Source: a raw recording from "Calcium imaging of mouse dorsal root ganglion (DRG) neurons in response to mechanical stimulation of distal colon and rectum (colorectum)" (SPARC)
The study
Colorectum, spinal nerves and attached T12 to S1 DRGs are kept alive ex vivo in warm Krebs solution. The colorectum is distended, sheared by fluid flow or exposed to chemicals while a whole ganglion is imaged, to find which neurons respond and where they lie.

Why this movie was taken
One of many recordings across mice, ganglia and stimuli; not chosen for its content. L6 DRG, female, 16 weeks, zymosan group; stimulus, read from the file name, is mucosal shear. VGLUT2 sensory neurons express GCaMP6f (brighter when calcium rises); only a small share of a ganglion's neurons serve the colon. Widefield. Top: fluorescence as deposited, reduced in size. Bottom: same field, aligned, each spot's rise over baseline relative to its surroundings (black none, white 8%), lightly smoothed; it hides field-wide changes, and focus shifts, movement or debris can light it up. Rings or crescents appearing with tissue shifts are probably dust. 175 frames, one in 12 of 2100, over about 35 s (timed from this mouse's other recordings); brief events can be missed. Stimulus onset and scale unrecorded.

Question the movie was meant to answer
Do any neurons in this ganglion change their calcium signal during colorectal mucosal shear, and if so which, where and when?

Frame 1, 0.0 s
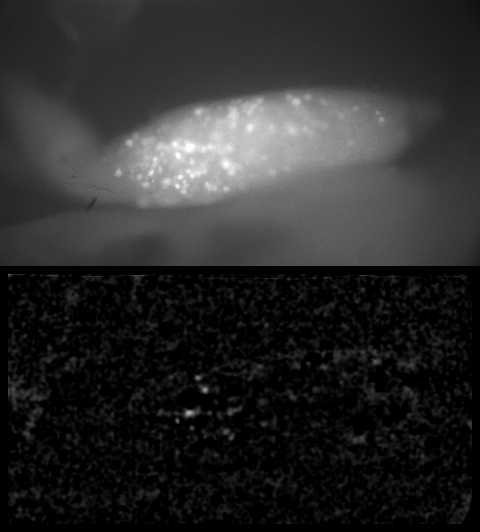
This L6 dorsal root ganglion holds the cell bodies of sensory neurons, each with one axon that splits toward the periphery and the spinal cord. In mice, L6 carries much of the pelvic nerve supply to the distal colon and rectum. Fluid shear across the mucosa should open mechanically gated channels in the few endings tuned to it. Spikes then travel up the axon, and those that invade the soma open voltage-gated calcium channels, so GCaMP6f brightens there within tens of milliseconds and fades over several hundred or longer. Zymosan inflammation of the colorectum can sensitize such afferents in other work, so more of them may respond or fire harder.

At the start, the ganglion looks intact and mostly quiet. Dozens of somata stand out, densest near the end that tapers into the thicker nerve trunk, but this brightness mixes indicator level, resting calcium and depth, and does not show firing. Against baseline, only a few small spots within or beside that dense group are slightly raised. They could be neurons with ongoing activity, somata settling from higher calcium, or a slight tissue shift at bright cell edges. One frame cannot separate these, and nothing yet can be tied to shear.

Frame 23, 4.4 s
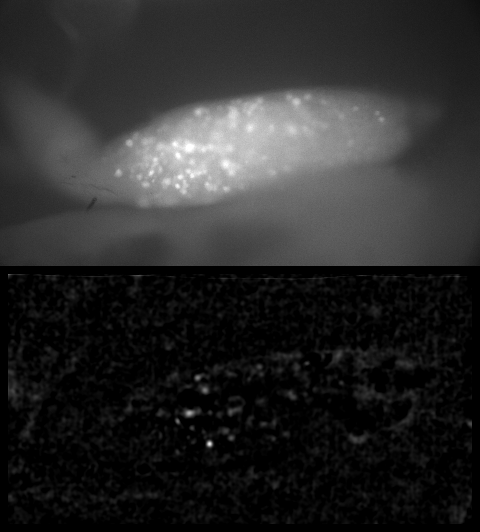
One neuron at the edge of the dense soma group probably fired a short burst. Its GCaMP6f signal is absent at 1.4 s, appears at 2.2 s, peaks near 3.0 s, then dims but stays clearly raised at 4.4 s. A fast rise with slower decay in one compact, soma-sized spot fits spikes invading the cell body, with calcium entering through voltage-gated channels faster than pumps and buffers clear it. The lingering signal could also mean a few later spikes keep topping it up. Movement is unlikely, because neighbouring somata did not change with it.

The small spots raised at the start hold nearly steady, which argues against discrete bursts there; stable resting differences or slight misalignment are likelier. The faint arcs toward the far end look like tissue shift.

With only one neuron rising, and shear onset unknown, this could be a shear-sensitive colorectal afferent or a spontaneously firing cell, perhaps sensitized after zymosan.

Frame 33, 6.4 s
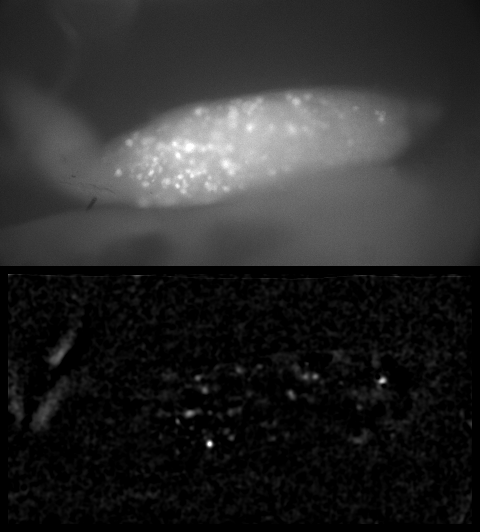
The neuron at the edge of the dense soma group is probably still firing. Its GCaMP6f signal climbs again from 4.4 s to about 4.8 to 5.4 s and remains strong at 6.4 s, so my earlier "short burst" is now better read as sustained or repeated firing. GCaMP6f would normally decay well within three seconds of a brief burst, so calcium entry probably continues, though slow clearance could contribute. A slowly adapting afferent would behave this way under maintained shear, but so would a spontaneously active neuron.

Toward the opposite end, a compact spot appears beside a small group of somata at 6.0 s and strengthens by 6.4 s, while several spots along the upper margin also brighten. These may be newly recruited neurons. However, long streaks along the adjacent nerve tissue change at 6.4 s and the far-end arcs fade, so the tissue is moving or refocusing. Whether the new spots persist once it settles should help decide.

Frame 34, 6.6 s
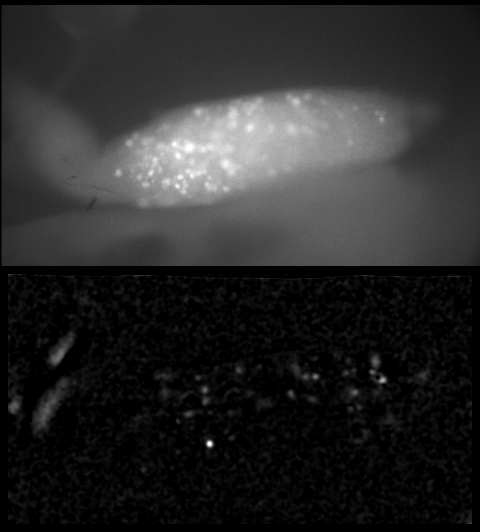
Several neurons begin to take up calcium together, while the edge neuron stays high. At 6.6 s the GCaMP6f signal makes its first small step, about 4% of resting fluorescence, in a few compact somata at the far end and in one deeper in the ganglion, between the edge neuron and the upper margin. Spikes arriving in several axons at once would do this, as would a stimulus that starts and reaches several endings.

The far-end soma that rose from 6.0 s is already past its peak. The two bright somata beside it form the dark core among the new patches, but their own fluorescence changes by no more than about 3%, so sliding of these bright cells does not explain the patches around them. A neighbour's brief burst followed by other cells' first spikes fits better.

The whole ganglion is displaced between 6.2 and 6.6 s, and the nerve streaks light up with it, so part of each step could still come from focus. That displacement may itself mark colorectal flow or contraction tugging on the attached nerve, although no stimulus signal is recorded.

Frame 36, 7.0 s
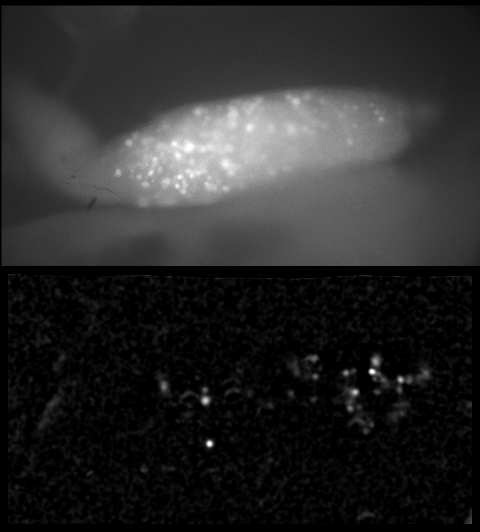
A group of neurons is now being recruited at once, most of them at the far end. Within 0.4 s the GCaMP6f signal climbs smoothly in several compact somata there, the strongest by about 15% of resting fluorescence, and new cells become visible in the raw fluorescence beside somata that do not change. Calcium entering through voltage-gated channels during trains of spikes would build up in this graded way.

The deeper neuron, between the edge neuron and the upper margin, rises in step with them to about 10%, and the neuron at the upper margin above the dense group starts slightly later. The edge neuron, active for more than four seconds already, holds steady and does not share their onset.

The recruitment coincides with the displacement of the ganglion that began at 6.2 to 6.6 s. Refocusing could add to it, and the arcs beside the deeper neuron are positional, probably dust. But displaced cells should leave paired bright and dark edges, whereas the far end gains bright soma-sized spots almost without dark partners. A shared drive from the colorectum, possibly the start of shear, is the simplest explanation.

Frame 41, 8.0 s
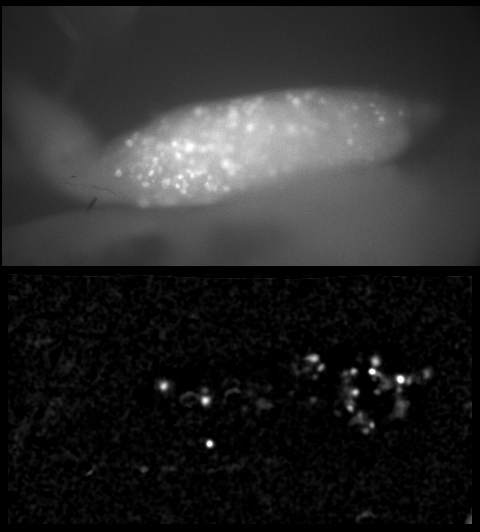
About a dozen neurons now hold raised calcium, so the ganglion is carrying a broad, probably shared, afferent discharge. Most lie at the far end. The strongest, nearest the tapered tip, reaches about 20% above resting GCaMP6f fluorescence and is newly distinct in the raw image; another climbs to about 18%. The upper-margin neuron becomes round and reaches about 9%, and the deeper neuron settles on a plateau near 10%. The edge neuron stays high.

Onsets are staggered by up to a second: some cells are nearly at their peak by 7.2 s, while one beside the upper margin at the far end only begins to climb then. Tissue movement should change neighbours at the same moment, so this spread favours spiking at different rates. Bright resting somata among them stay almost constant, which also argues against a general gain of focus.

In this mouse's distension recording, most of these same positions brighten with repeated pressure pulses, as expected of mechanosensitive colorectal afferents. Here the drive is probably flow, but its onset was not recorded.

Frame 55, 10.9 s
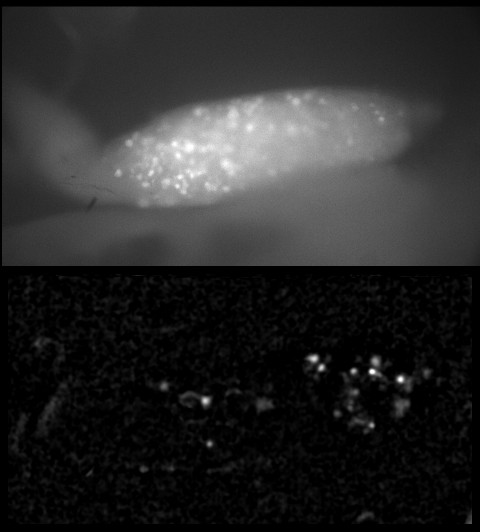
The recruited neurons now diverge, as expected if their endings adapt at different rates. The edge neuron eases from about 17% above resting GCaMP6f fluorescence to about 6 to 7% by 10.9 s, and the upper-margin neuron falls from 9% to 4%; in both, calcium entry has probably dropped below what pumps and buffers remove. The strongest far-end neuron also drops, from about 20% to 12%, yet stays clearly active.

Others hold. The deeper neuron keeps a plateau of 8 to 10%, and several far-end somata remain within a percent or two of their peaks, one of them peaking only near 10 s. Sustained calcium of this kind suggests continued spiking, as in slowly adapting afferents under maintained force.

The tissue keeps nearly the displaced position it took at about 7 s. Cells that decline, hold or still rise while position stays almost constant are hard to explain by movement. The nerve streaks do vary, peaking near 9.5 to 9.9 s, so small shifts continue and may account for brief distortions such as the stretched upper-margin signal at 10.5 s.

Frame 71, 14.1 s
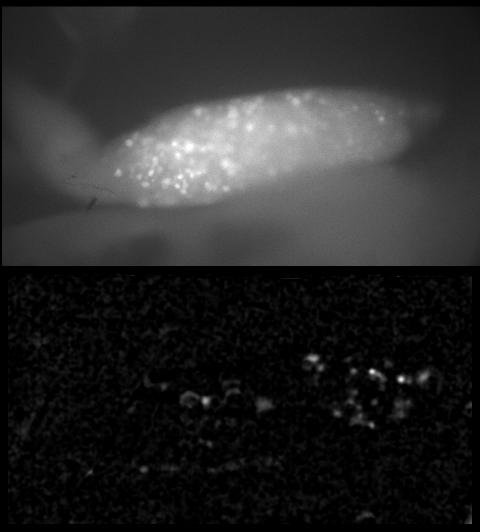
The edge neuron probably fires one more bout before quieting. Its GCaMP6f signal recovers from 6 to 7% near 10.9 s to 9 to 10% between 11.5 and 12.5 s, then falls in place to about 3% by 14.1 s. Repeated bouts over about twelve seconds fit better than one burst, and the final drop, spread over more than a second, fits pumps and buffers clearing calcium after spikes slow or stop.

Most far-end neurons also wane, each at its own pace: one drops from about 10% to 6%, another from 13% to 10%, and one loses nearly all its rise by 12.5 s. The strongest, near the tip, fluctuates between about 10 and 15%. The upper-margin neuron, steady near 4% until 12.5 s, slips to about 2%, leaving an arc as its weak surroundings show through. The deeper neuron declines only slightly. Adaptation to maintained force would give this spread.

A diffuse signal at the far tip rises against the trend, peaking near 13.3 s; it may be another cell or passing fibres. A faint mid-ganglion spot near 13.1 s, under 2%, is too weak to call.

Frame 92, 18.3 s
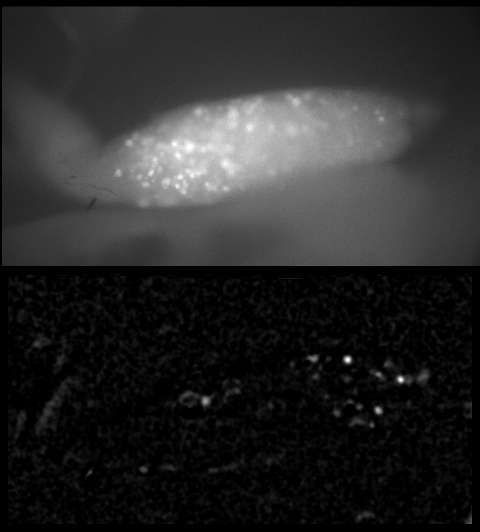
Two neurons begin firing about eight seconds after the main group. One lies near the upper margin toward the far end, distinct from the earlier upper-margin neuron. Its GCaMP6f signal creeps up from about 14 s, climbs steeply from 15.3 s, eases slightly and peaks at about 17% near 17.7 s, staying round and fixed. The other lies deeper in the far end: it steps from about 4% to 9% between 14.5 and 15.1 s, dips, and reaches about 11% by 18.3 s, becoming visible in the raw image. Seconds of elevation suggest repeated spikes that outpace clearance.

Meanwhile the early responders keep adapting. One of the strongest drops from 10% to about 2 to 5%, while the tip-side neuron holds near 10% and the deeper mid-ganglion neuron sits on a plateau near 6%. The edge neuron is quiet.

The late cells could have higher thresholds, or endings at sites reached later by flow or a contraction. Because the tissue barely changes position as they start, and their neighbours are falling, refocusing is a poor explanation. Spontaneous firing remains possible for either.

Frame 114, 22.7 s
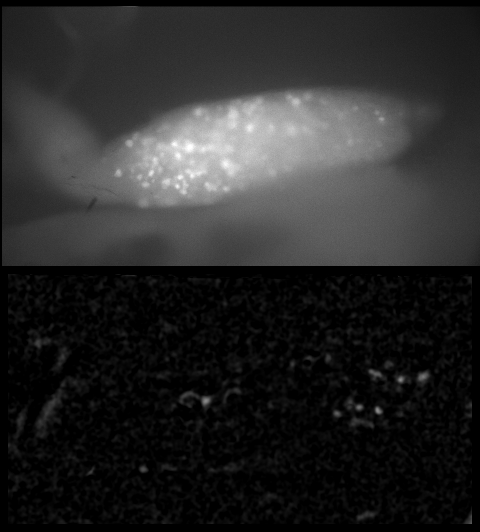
The tip-side far-end neuron fires a second bout while the late upper-margin neuron winds down. The tip-side cell, raised since about 7 s, climbs from 10% to about 14% above resting GCaMP6f fluorescence near 19 to 19.7 s, drops to 7% near 20.6 s, recovers to nearly 10% at 21.3 s and falls to about 4% by 22.3 s. The upper-margin neuron eases to 3% at 20.7 s, recovers to nearly 8% at 21.5 s and reaches baseline by 22.7 s.

Both cells therefore share a dip and a partial recovery. A general loss of focus does not easily explain it: the late deep far-end neuron is near its own maximum of about 13% at that moment, the mid-ganglion plateau neuron stays at 6 to 7%, and resting bright somata beside the tip-side cell barely change. A common fluctuating drive, such as uneven flow or a colorectal contraction, would fit, but two cells could also coincide by chance.

Most early responders are now close to baseline, and the edge neuron stays quiet. The activity has narrowed from a broad discharge to a few persistent cells.

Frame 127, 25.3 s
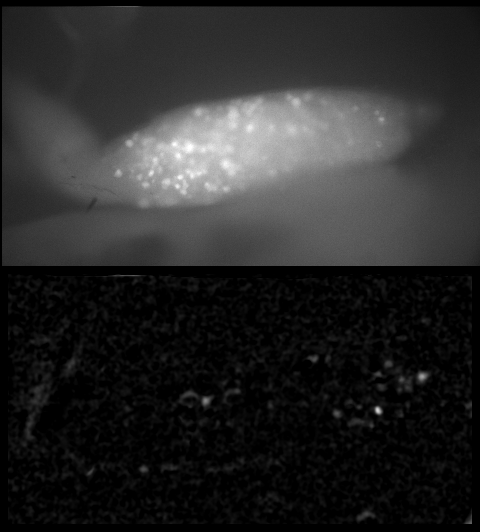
The late deep far-end neuron keeps firing and probably intensifies. Its GCaMP6f signal, raised since about 15 s, sags to about 8% near 23.1 s and climbs back to nearly 12% by 24.1 s, then holds to 25.3 s. A second-long build-up in one compact soma fits a new bout added to ongoing spiking. The soma now looks ring-like in the raw image, as expected when indicator fills the cytoplasm around a dimmer nucleus, so sharper focus may contribute a little, but cannot account for a rise that began eight seconds earlier.

The signal at the far tip also grows, from about 5% to 8%, while the tip-side neuron next to it subsides to 2 to 4%. The mid-ganglion plateau neuron holds near 6%; its flanking arcs stay fixed and are positional, but the neuron itself rose and has declined while they did not.

Most early responders rest near baseline, and neither the edge neuron nor the upper-margin neurons resume. The ganglion remains displaced and the nerve streaks still fluctuate, so whatever moved the tissue at about 6.4 s has probably not ended.

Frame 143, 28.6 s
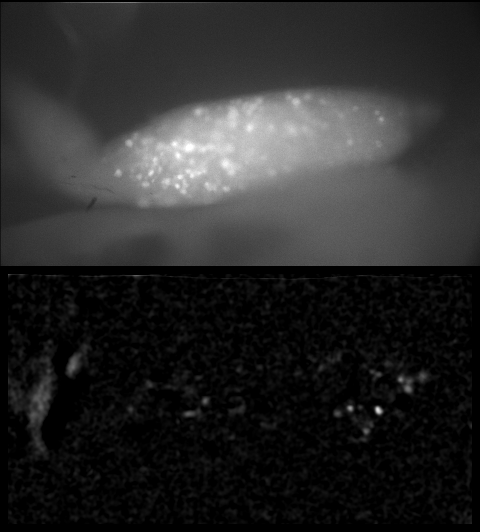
The tissue returns toward its starting position at 28.4 to 28.6 s, about 22 seconds after it was displaced. The nerve streaks flare, the arcs around the mid-ganglion neuron vanish and the small stable spots of the first seconds reappear in the dense group. Those signals were positional. The return probably marks the end of flow or of a contraction, although no stimulus signal confirms it.

Before it, the deep far-end neuron stays active, dipping to about 9% near 26 s and reaching 13 to 14% by 28 s. A neighbouring soma deeper in the ganglion, which had fired briefly in the first recruitment and then quieted, builds again from near 1% to about 6% between about 26 and 28.6 s. This second rise starts before the shift, so movement alone does not explain it; renewed spiking does.

The mid-ganglion plateau neuron has eased to about 4 to 5%, and the tip-side neuron is at 3 to 6%, so both still carry some calcium. If the stimulus has ended, these residual signals should now clear; the next seconds can test that.

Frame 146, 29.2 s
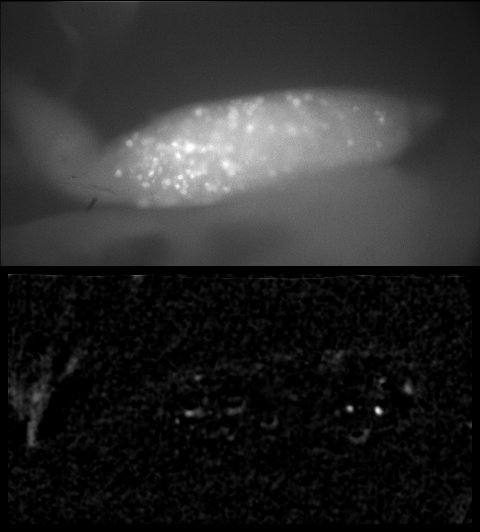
Some neurons now switch off while two keep firing. As the tissue settles near its starting position, the tip-side neuron loses nearly all its remaining GCaMP6f rise, from about 5% to under 1%, by 29.2 s, and the mid-ganglion plateau neuron starts a smooth decline from about 4.5% to 3%. A gradual fall spread over several frames is what pumps and buffers produce when spikes stop; a positional offset should have vanished with the jump itself, as the arcs did. Their timing suggests that the force driving them ended at about 28.5 s.

The two deep far-end somata do not follow. Their signals stay round and high, near 13% and 6 to 7%, through the shift and the partial rebound of the nerve streaks. They may fire on after the stimulus, respond to its release, or be spontaneously active. Half a second is too short to separate these. Refocusing is unlikely to be the main cause, because both were rising or raised before the tissue moved.

No further neuron is recruited beyond a weak brightening of the far-end soma that had fired first at about 6 s.

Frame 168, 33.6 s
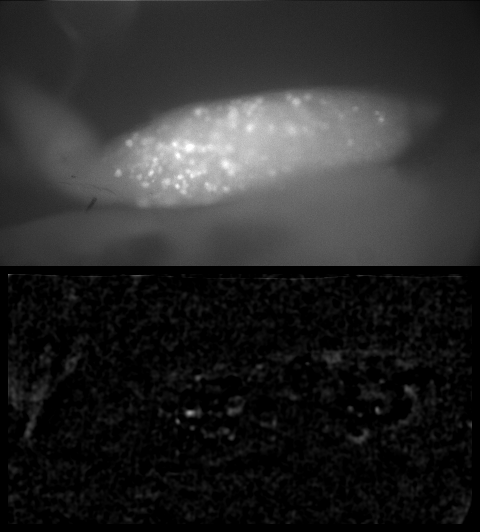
The last active neurons clear their calcium one after another, as expected if each stops firing separately. The mid-ganglion plateau neuron finishes first, fading smoothly to about 1% by 31.5 s. Its decline over about three seconds after the tissue returned fits slow clearance or a few trailing spikes, and settles the earlier doubt in favour of real activity. The steady spots that remain in the dense group are the positional ones from the first seconds, not this neuron.

Of the two deep far-end somata, the one farther from the tip holds near 7% until 30.2 s and falls below 1% by 31.6 s, with a small flicker to about 3% afterwards. The one nearer the tip stays near 11 to 12% until about 32.2 s, then drops in steps to about 7% by 33.6 s and dims, without quite vanishing, in the raw image. The small resting somata beside it barely change, so a uniform loss of focus does not explain the fall.

Both outlast the presumed end of stimulation by two to four seconds. That could be after-discharge, perhaps favoured by zymosan, or spontaneous firing.

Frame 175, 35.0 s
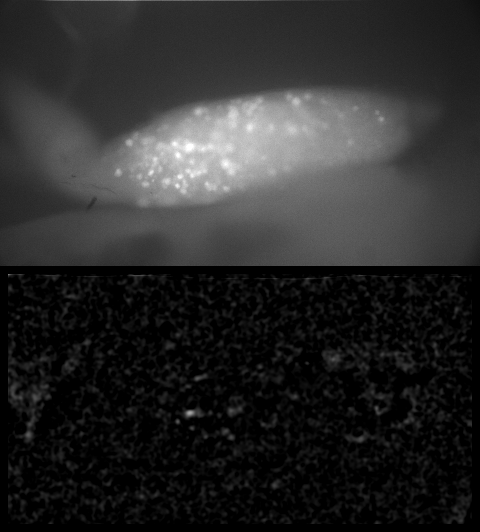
The ganglion is nearly quiet as the recording ends. The deep far-end neuron nearer the tip continues its slow decline, from about 7% to 4% above resting GCaMP6f fluorescence, so calcium is still being cleared or topped up by a few spikes. Its neighbour flickers around 3%. No neuron starts a convincing new bout. The steady spots in the dense group match those of the first seconds and are offsets, not firing.

Overall, about a dozen neurons, most at the far end, took up calcium together within about a second of the tissue displacement at 6.4 s. They adapted at different rates while the tissue stayed displaced, and the residual signals faded around or after its return at 28.5 s. Two more neurons became strongly active from about 14 to 15 s, and the edge neuron started more than four seconds before the displacement. This looks like a mechanically driven population of colorectal afferents, with the edge neuron firing independently at first. The link to shear is strong circumstantial evidence, not proof, because the stimulus was not recorded and flow may also distend the bowel or tug the nerve.

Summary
Colorectal sensory neurons turn mechanical force at their endings into spikes. Spikes that invade the soma in the ganglion admit calcium, so GCaMP6f brightens until pumps and buffers clear it. Here a broad response appeared. The ganglion was displaced at about 6.4 s and returned at about 28.5 s. Within about a second of the displacement, roughly a dozen neurons, most at the far end, rose by 5 to 20%, then adapted at different rates: some were near baseline by 16 s, while a mid-ganglion neuron held a plateau until the return and then faded over about three seconds. A late upper-margin neuron fired from about 14 to 22.5 s. A deep far-end neuron was strongly raised from about 15 s to beyond 32 s, and its neighbour fired at 7 to 12 s and again from 26 to 31 s. A neuron at the edge of the dense soma group behaved separately, rising from about 1.4 s, before any displacement, and falling to a trace after 14 s. Most somata did not change.

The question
Yes: many neurons changed their calcium signal. The clearest are the far-end group (absent at 5.8 s, strong at 8.0 s), the mid-ganglion neuron (rising from 6.6 s, gone by about 31.5 s), the edge neuron (absent at 0.0 s, strong at 7.0 s) and the late upper-margin neuron (strong at 17.9 s). Movement coincided with the group onset and may add to it, but resting bright somata nearby changed by only about 3% or less, and the signals decayed while the tissue stayed in place. The arcs and the steady spots in the dense group are positional. Shear is the probable cause: this mouse's other shear recording shows responses over about the same period, and most of these positions also rise with repeated pulses in its distension recording. It is not proven, because the stimulus was not recorded and flow may also stretch the bowel or tug the nerve. Very brief or field-wide responses could be missed.

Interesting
1. Most early responders here also rise in the distension recording, while the late upper-margin neuron does not. In other work L6 holds afferents responding to both stimuli (muscular-mucosal) and to shear alone (mucosal) [PMC6513768], so these may be the two classes; confidence is moderate for the first and low for the second, which started late. Repeated shear and distension with recorded pressure and flow would test it.

2. Under one apparently constant drive, some neurons adapted within seconds, others held for over 20 s, and two outlasted the presumed end of stimulation. This could reflect different endings, or after-discharge favoured by zymosan. I am sure of the different time courses, not of the cause. Single-fibre recording during timed shear in zymosan and saline mice would separate these.

3. The edge neuron fired about five seconds before the displacement and was quiet for the second half of it. It was probably active spontaneously here, though it also rose from the second pulse of the distension recording, so it may be an irregular colorectal afferent. No-flow controls of several minutes would show its background rate.

